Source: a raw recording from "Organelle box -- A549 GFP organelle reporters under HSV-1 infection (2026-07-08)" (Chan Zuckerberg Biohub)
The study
Live A549 human lung adenocarcinoma cells, each well carrying one GFP-tagged organelle marker (SEC61B, TOMM20, TOMM70, PEX3 or ATP1B3), are left uninfected or infected with mCherry-tagged herpes simplex virus 1 (HSV-1) at MOI 3 and imaged on a spinning-disk confocal.

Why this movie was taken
It is one field of many (well C1, infected; 32 infected fields in wells B1 and C1 and 18 uninfected fields in wells A1 and D1 with this marker), collected to record organelles and cells over time with and without virus. It was not chosen for what it shows. Top left: GFP-SEC61B, endoplasmic reticulum, a maximum projection that may not span the whole cell depth. Top right: label-free phase, one plane. Bottom left: the virus's mCherry, which fills infected cells, one plane. Bottom right: Hoechst (DNA), one plane. Seven frames, at 0, 3, 6, 9, 12, 15 and 18 h after virus was added; 0.351 µm per pixel. Cells can move, divide or detach unseen between frames. Fluorescence has gamma 0.7 and fixed contrast, and the brightest parts can saturate; bleaching, drift and focus are uncorrected.

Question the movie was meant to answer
Do the ER marker, cell shape, nuclear DNA and viral mCherry signal change over 18 h after virus is added, and if so when and in which cells?

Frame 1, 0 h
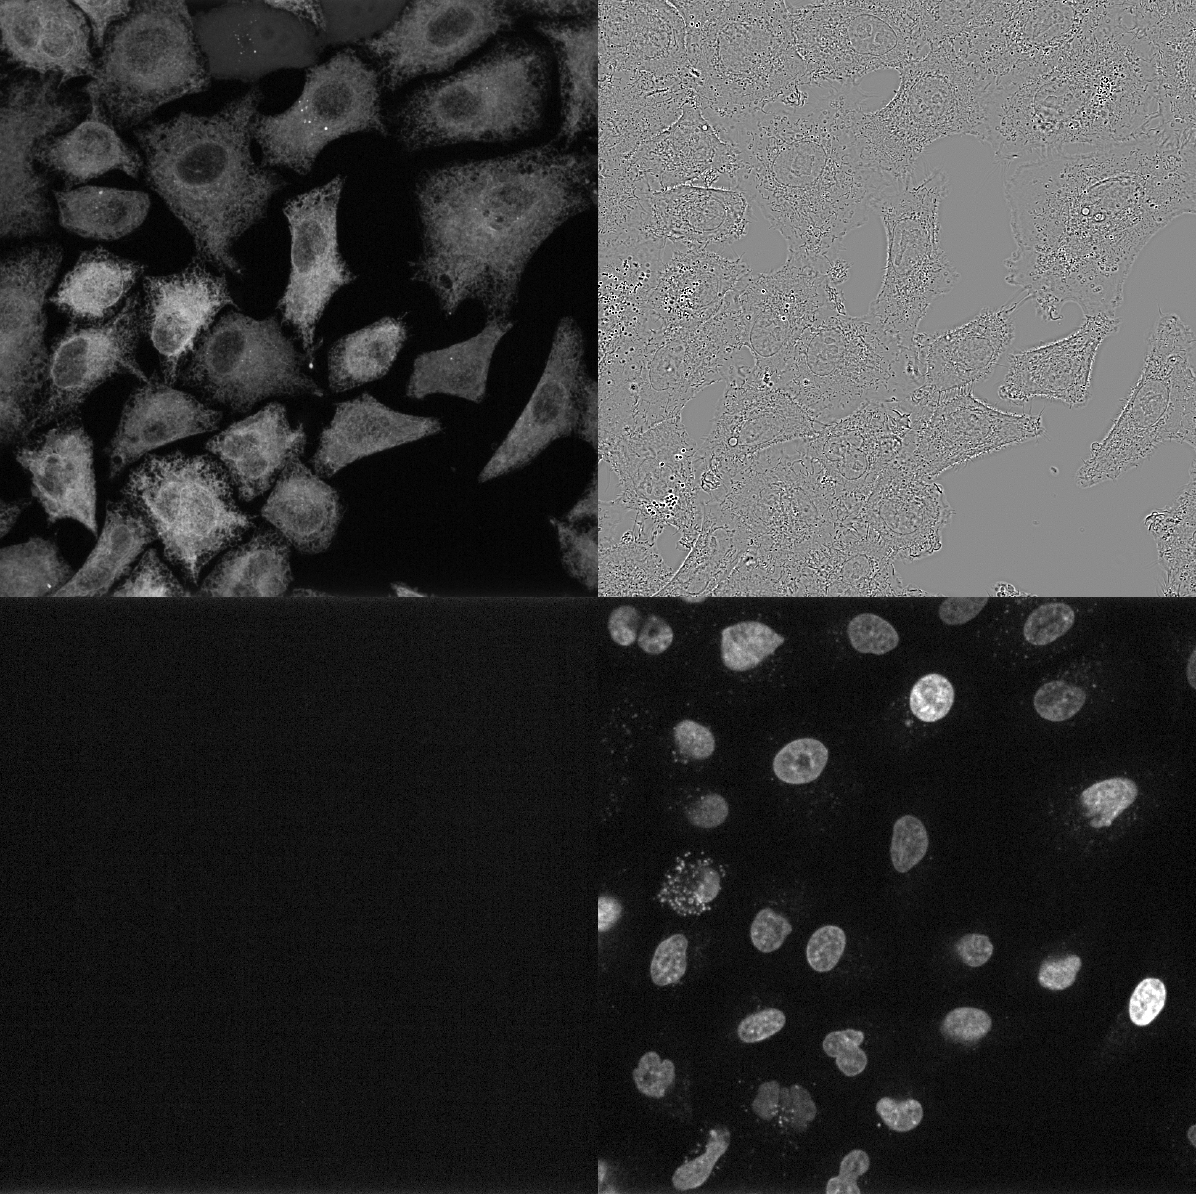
These A549 lung epithelial cells carry GFP on SEC61B, a subunit of the translocon through which new secretory and membrane proteins enter the ER, so the marker traces a membrane system running from the nuclear envelope to the cell periphery. HSV-1 delivers its DNA into the nucleus, where viral genes are transcribed and genomes copied; its glycoproteins are made at the ER, and new capsids leave through the nuclear envelope. The experiment therefore asks how ER, chromatin and cell shape change as viral mCherry accumulates.

At 0 h the cells show no sign of viral gene expression: mCherry is at background everywhere, as expected before the virus has had time to make protein. This does not show which cells have taken up virus. The cells are flat and attached, in a patchy sheet with open gaps, and SEC61B forms a reticulum thinning toward the edges, with rims around many nuclei. Its level varies several-fold between cells, probably from unequal transgene expression, so each cell is its own best baseline. Most nuclei are oval with textured chromatin and dark, probably nucleolar, areas; several are already lobed or paired, and a few cells have Hoechst-positive cytoplasmic specks. These irregularities therefore precede any detectable viral expression.

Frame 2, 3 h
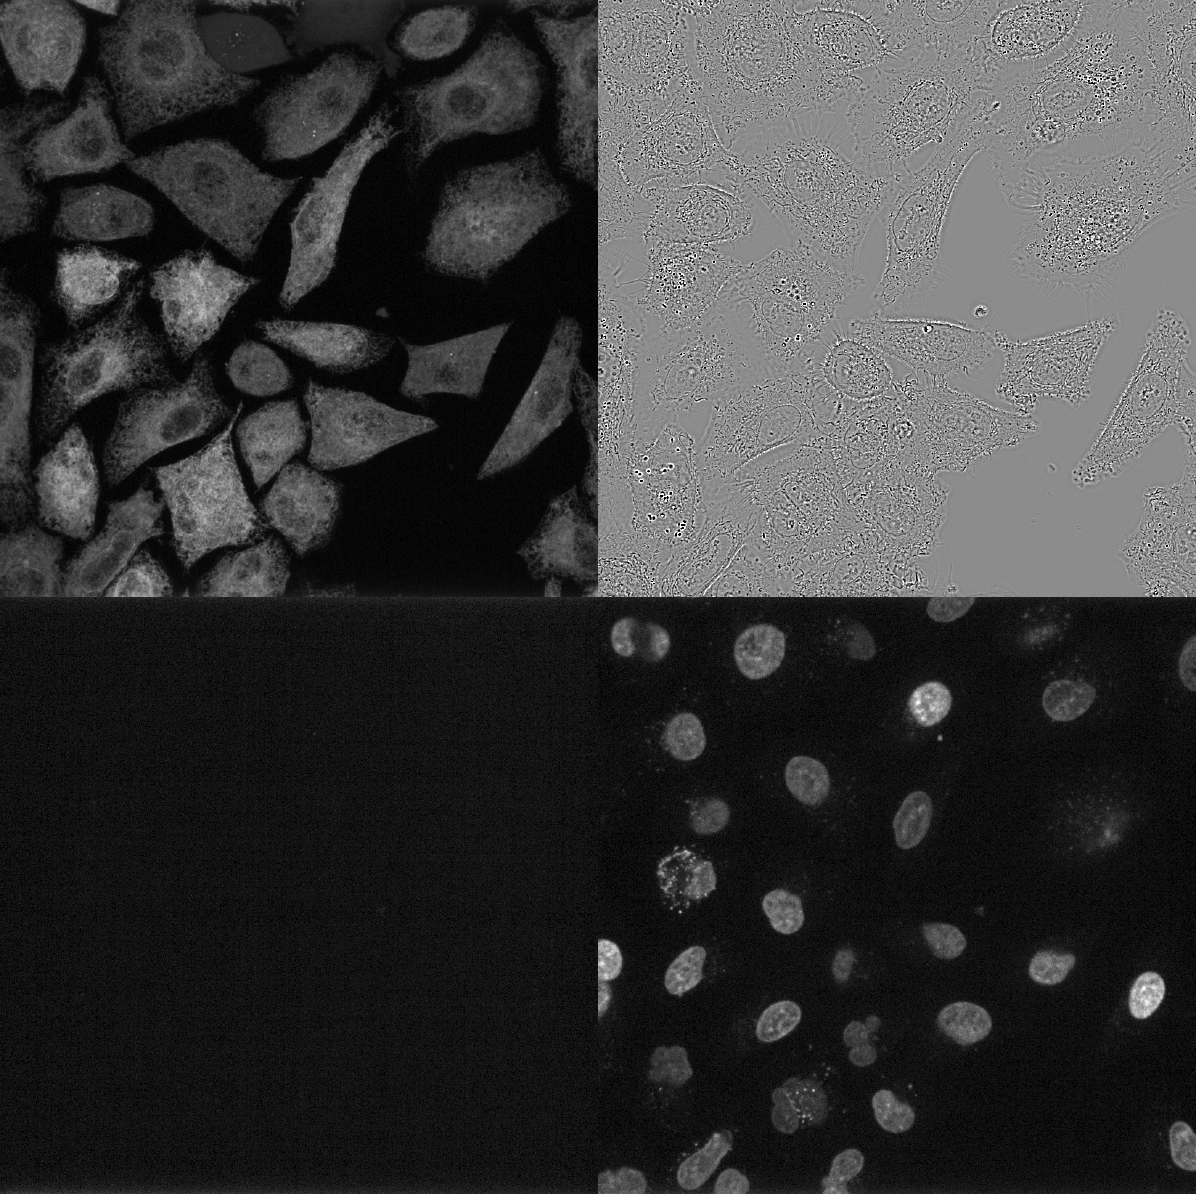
The cells are still in a phase without detectable viral protein: mCherry remains at background in every cell. At 3 h, HSV-1 elsewhere is typically expressing its early genes, so this probably means the reporter has not yet accumulated, not that infection has failed.

What has changed is cell shape. Most cells stay attached and have moved or remodelled, and the ER has followed: one bright cell has stretched into a long spindle. A few have pulled in instead. The large cell bordering the gap has a more compact ER, with fine fibres left around its edge, and its nucleus is blurred in the single Hoechst plane, probably because the cell has thickened and lifted it. A spread cell in the central cluster also appears to have become small and round. Ordinary motility, preparation for division or an early response to virus could each explain this.

SEC61B still forms a reticulum at broadly similar levels. It hides some nuclei more, perhaps from thicker cells or a shifted projection depth. Nuclei in focus keep textured chromatin, with no consistent change.

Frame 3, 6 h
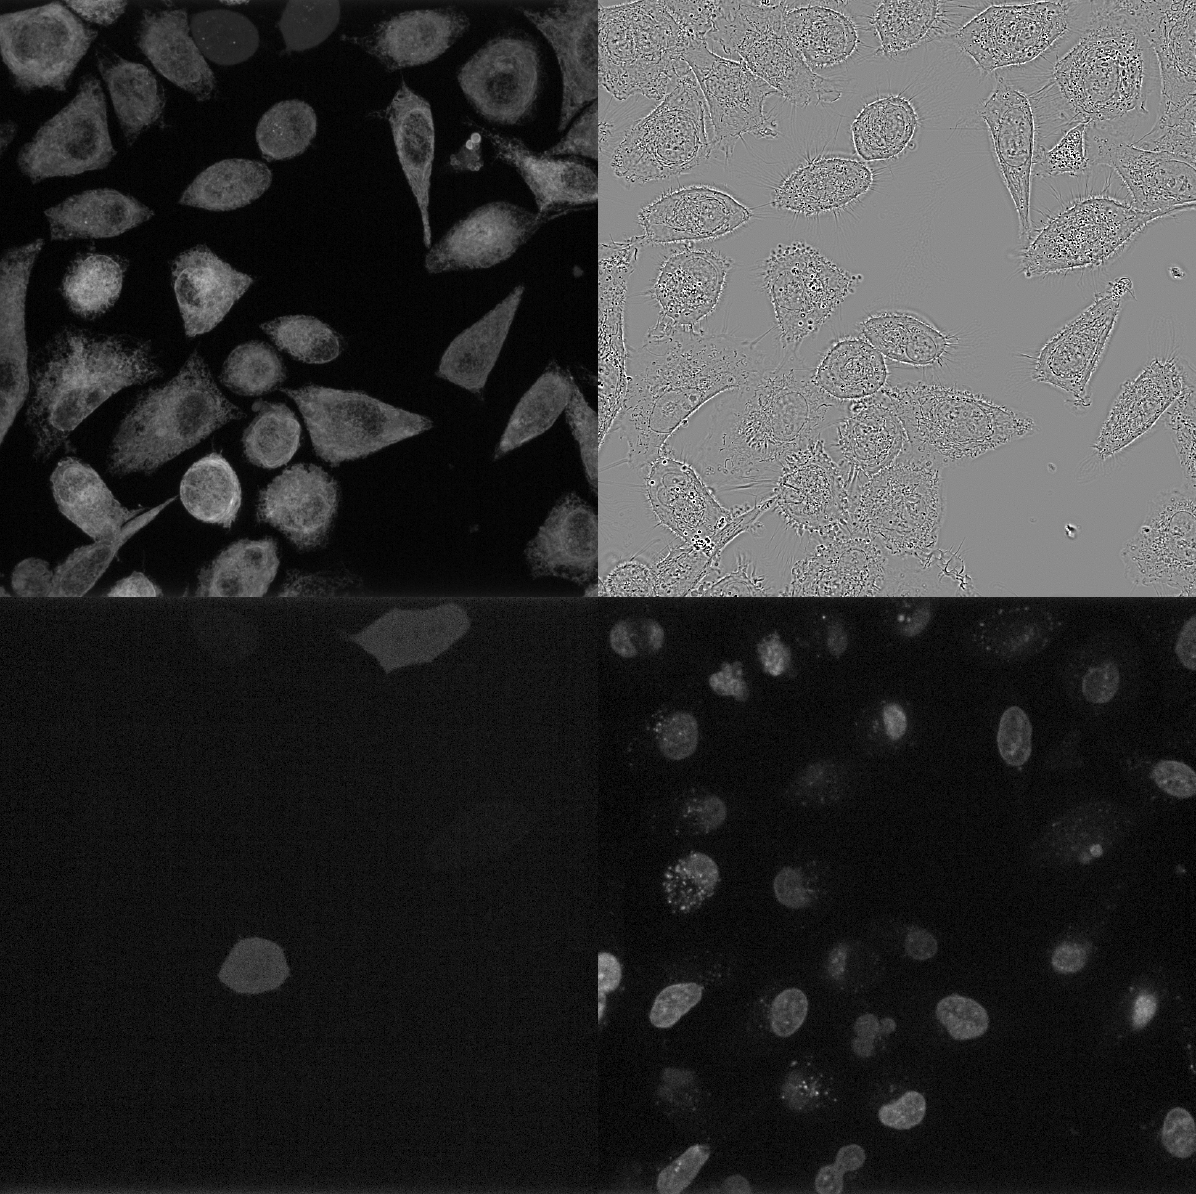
The first cells have now accumulated detectable viral protein. mCherry fills the small round cell of the central cluster and an angular cell at the top edge, and is barely above background in two others, probably including the large cell beside the gap. The central and gap cells had already pulled in at 3 h, which makes an early response to virus more plausible for them, though it does not prove it.

Retraction is now much more widespread than mCherry. Many spread cells have become spindles or rounded up, leaving fine fibres at their edges, and the ER-covered area falls from about 58 to 43% of the field. Three uninfected fields fill in further over the same interval, so imaging and culture alone do not explain it. HSV-1 elsewhere loosens adhesion and remodels the cytoskeleton, so many of these cells are probably infected below reporter detection, though no single cell's infection is shown by its shape.

The ER is drawn in with the cell body. In one newly rounded, mCherry-negative cell, SEC61B wraps the nucleus and becomes only slightly brighter although the footprint roughly halves. Several nuclei are dimmer or blurred, likely lifted from the Hoechst plane; in-focus nuclei show no consistent chromatin change.

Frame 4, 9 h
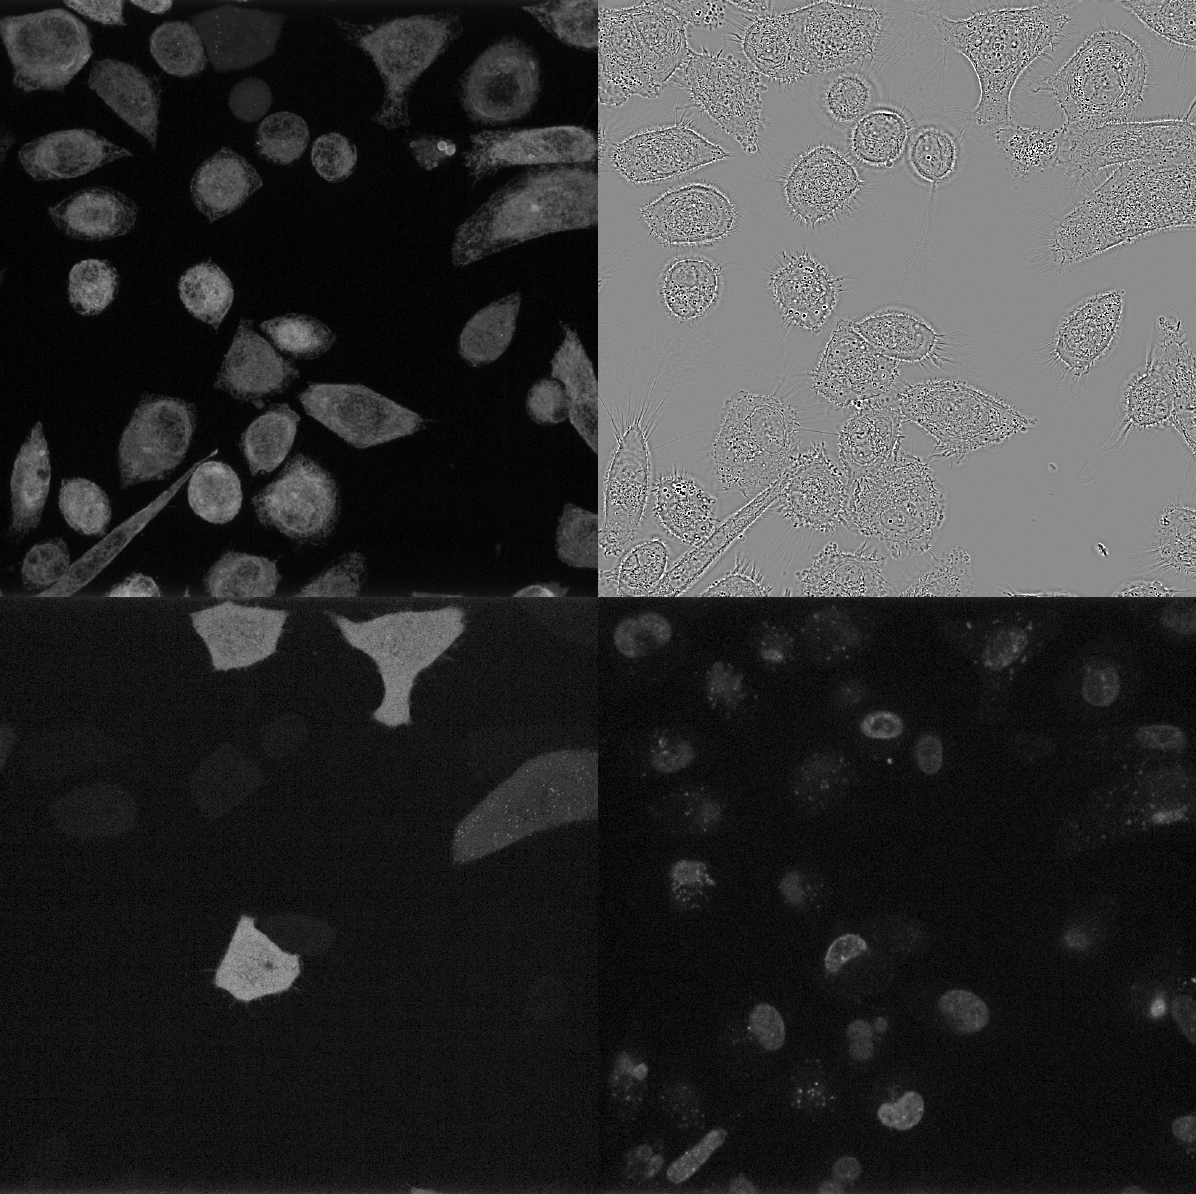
Viral gene expression is now accelerating and beginning in more cells. mCherry has risen several-fold in the central and top-edge cells, and a neighbouring top-edge cell has gone from barely detectable to bright. The large gap cell is now clearly positive, with puncta of unknown origin, and several others have just crossed background. This stagger may reflect differences in viral dose and entry time, or in what happens inside each nucleus, which in other cells is the larger source of variable onset (PMC5671993).

Within the field, shape does not track the reporter. The central cell, round at 6 h, has spread again, and the gap cell is broad and flat, while several mCherry-negative cells are rounded. The sheet as a whole still retracts, with ER cover down to about 35% of the field while uninfected fields hold or gain cover. Retraction therefore goes with the infected wells, but reversibly and out of step with mCherry in single cells.

The central nucleus now shows Hoechst as a bright crescent around a darker interior, and a weakly positive round cell has a rim-like nucleus. HSV-1 replication compartments elsewhere push host chromatin to the edge (PMC6832731), but one plane cannot exclude folding or focus. SEC61B follows cell shape, with no consistent infection-linked change.

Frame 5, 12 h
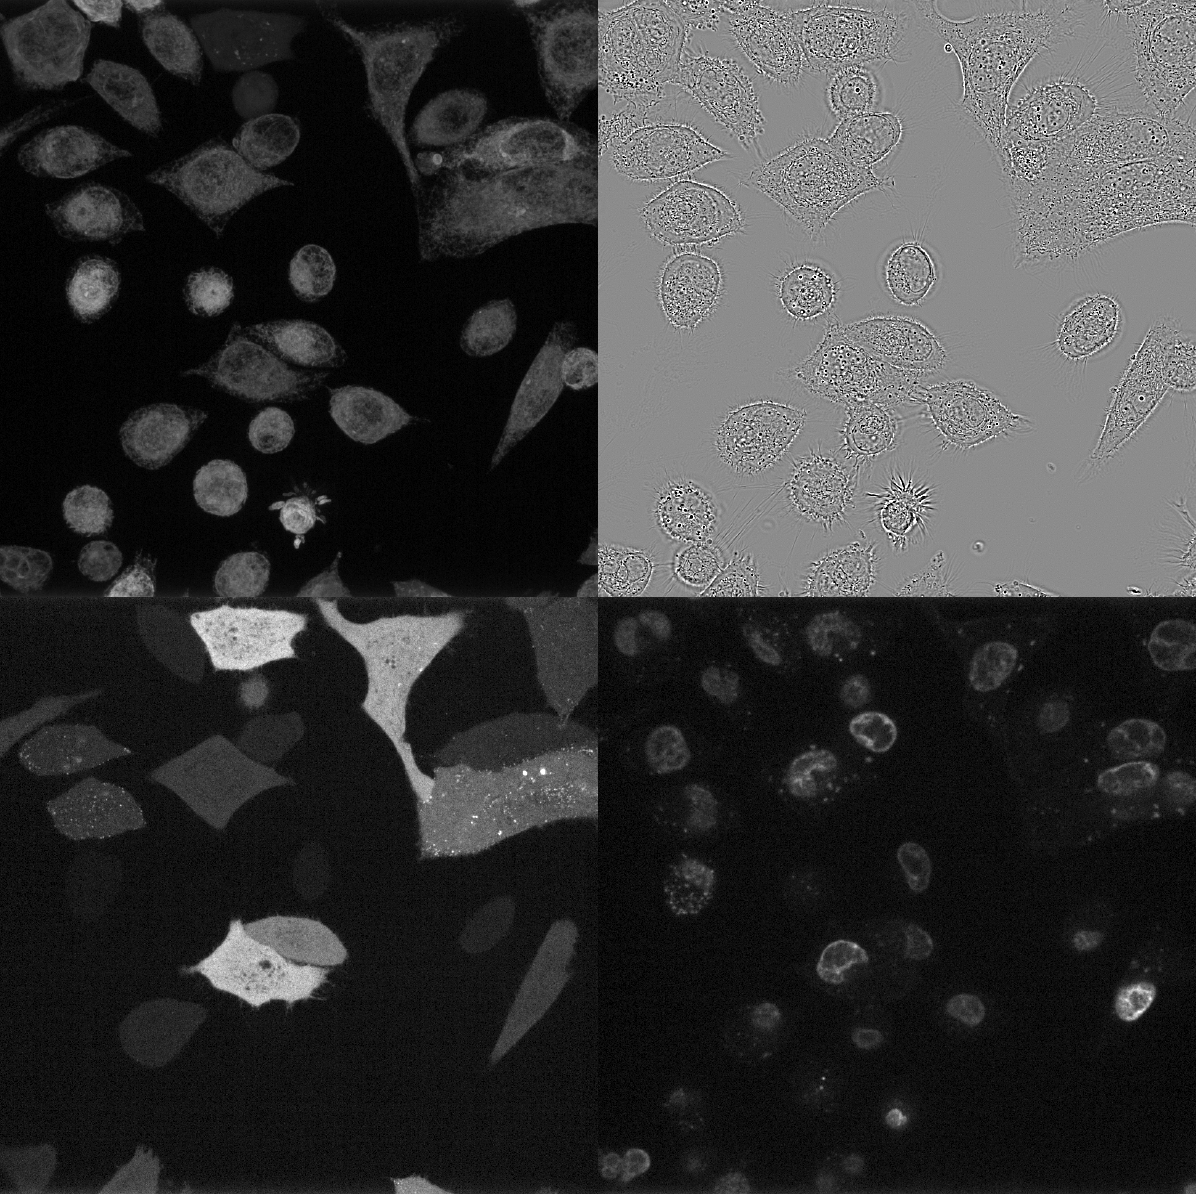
Viral gene expression has now spread through much of the field. The cell beside the central one has gone from barely positive to bright, and many others now carry faint to moderate mCherry. The earliest cells are brighter still, with mCherry-excluding holes in their cytoplasm, probably vacuoles or other compartments. Puncta have multiplied in the gap cell and appear in several moderately positive cells. Many are fine and scattered through the cytoplasm, but several of the larger ones in the gap cell lie inside the Hoechst outline of its nuclei, so an endosomal or lysosomal origin would not explain those; reporter gathered in the nucleus would.

Nuclear reorganisation is more convincing: several mCherry-positive cells, including weak ones, show Hoechst concentrated at the rim around darker interiors. This fits replication compartments displacing chromatin, although some nuclei have also come into better focus.

Several positive cells are spread or elongated, so reporter still does not predict rounding. In contrast, a broad mCherry-negative cell has collapsed onto spiky remnants, its ER footprint falling to under a third, with compact, bright ER and a small, bright nucleus; it is probably dying, from unknown cause. SEC61B elsewhere still mainly follows cell shape.

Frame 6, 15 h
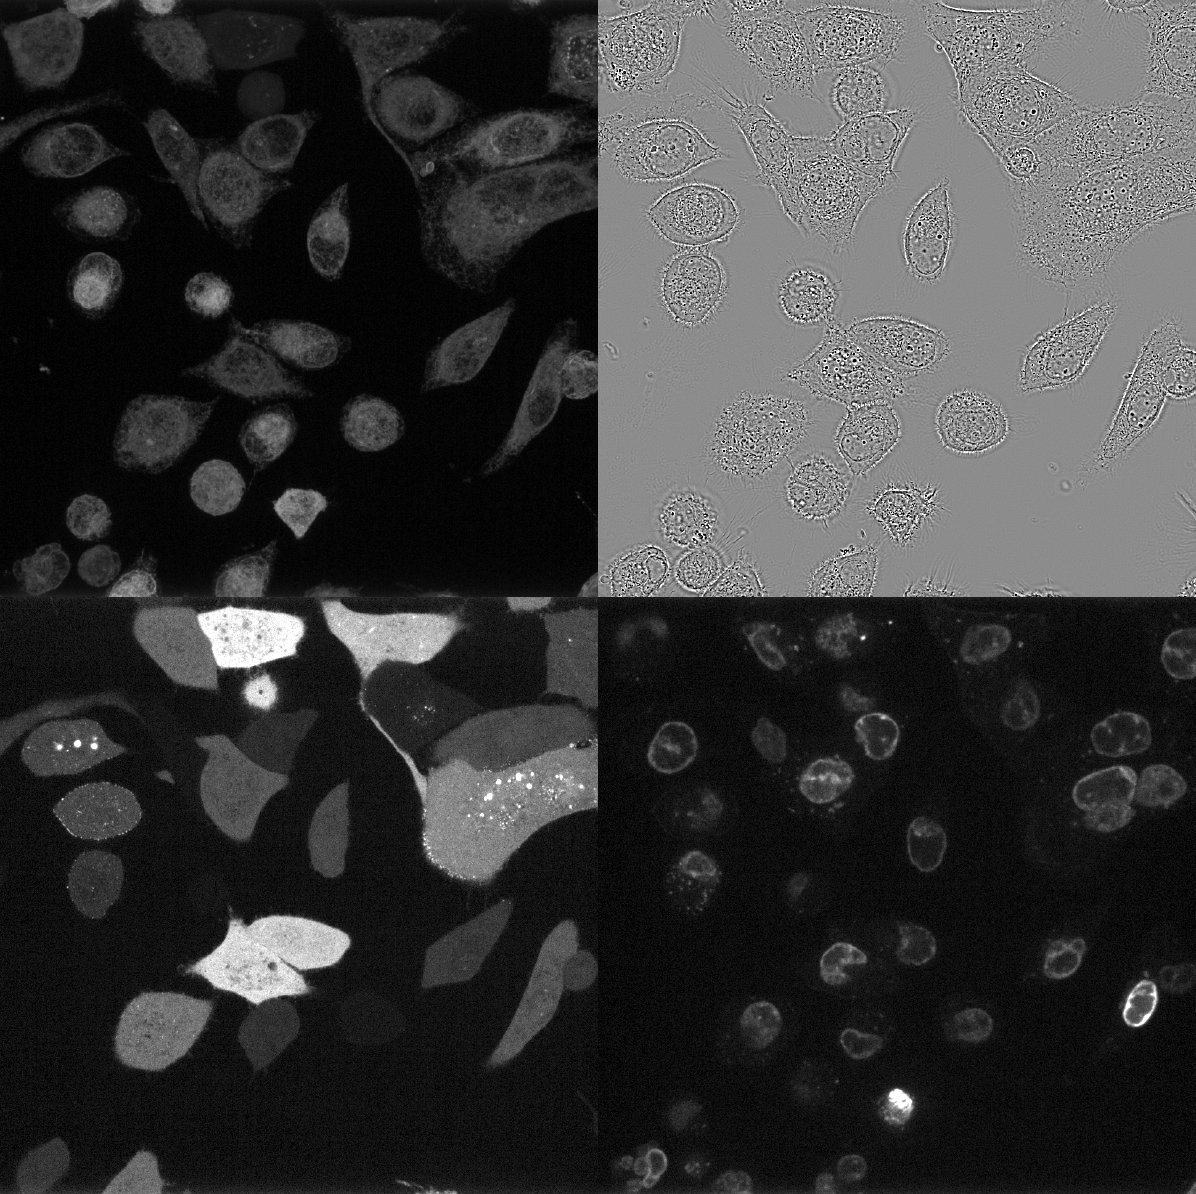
Viral gene expression is still rising and now reaches most cells, though many remain far dimmer than the first. The central cell's neighbour nearly matches it, the small round cell below the top-edge cell has gone from faint to bright, and the broad cell near the central pair has risen strongly.

mCherry puncta have coarsened: one cell that held many specks now has a few large bodies, and the gap cell's have enlarged. The large bodies lie within the Hoechst rim, in the chromatin-poor interior of the nucleus, so they are more likely growing nuclear assemblies or aggregates of reporter than endosomes or lysosomes, if the two planes match in depth. Finer cytoplasmic and edge puncta persist.

Several rounded, weakly positive cells have re-spread or elongated as mCherry rose, while one spread cell rounded up with very little mCherry; rounding is thus reversible here. More nuclei have Hoechst-rich rims and paler interiors, and some look larger, as expected if replication compartments expand, though focus contributes.

SEC61B now begins to change in itself: bright spots appear over the rim-stained nucleus of an mCherry-positive cell at the field edge, and faintly over that of the cell with large mCherry bodies. They may lie in or just above the nuclear envelope.

The collapsed cell loses its spikes and becomes a compact wedge without re-spreading, while its nucleus turns intensely Hoechst-bright, as in a dying cell.

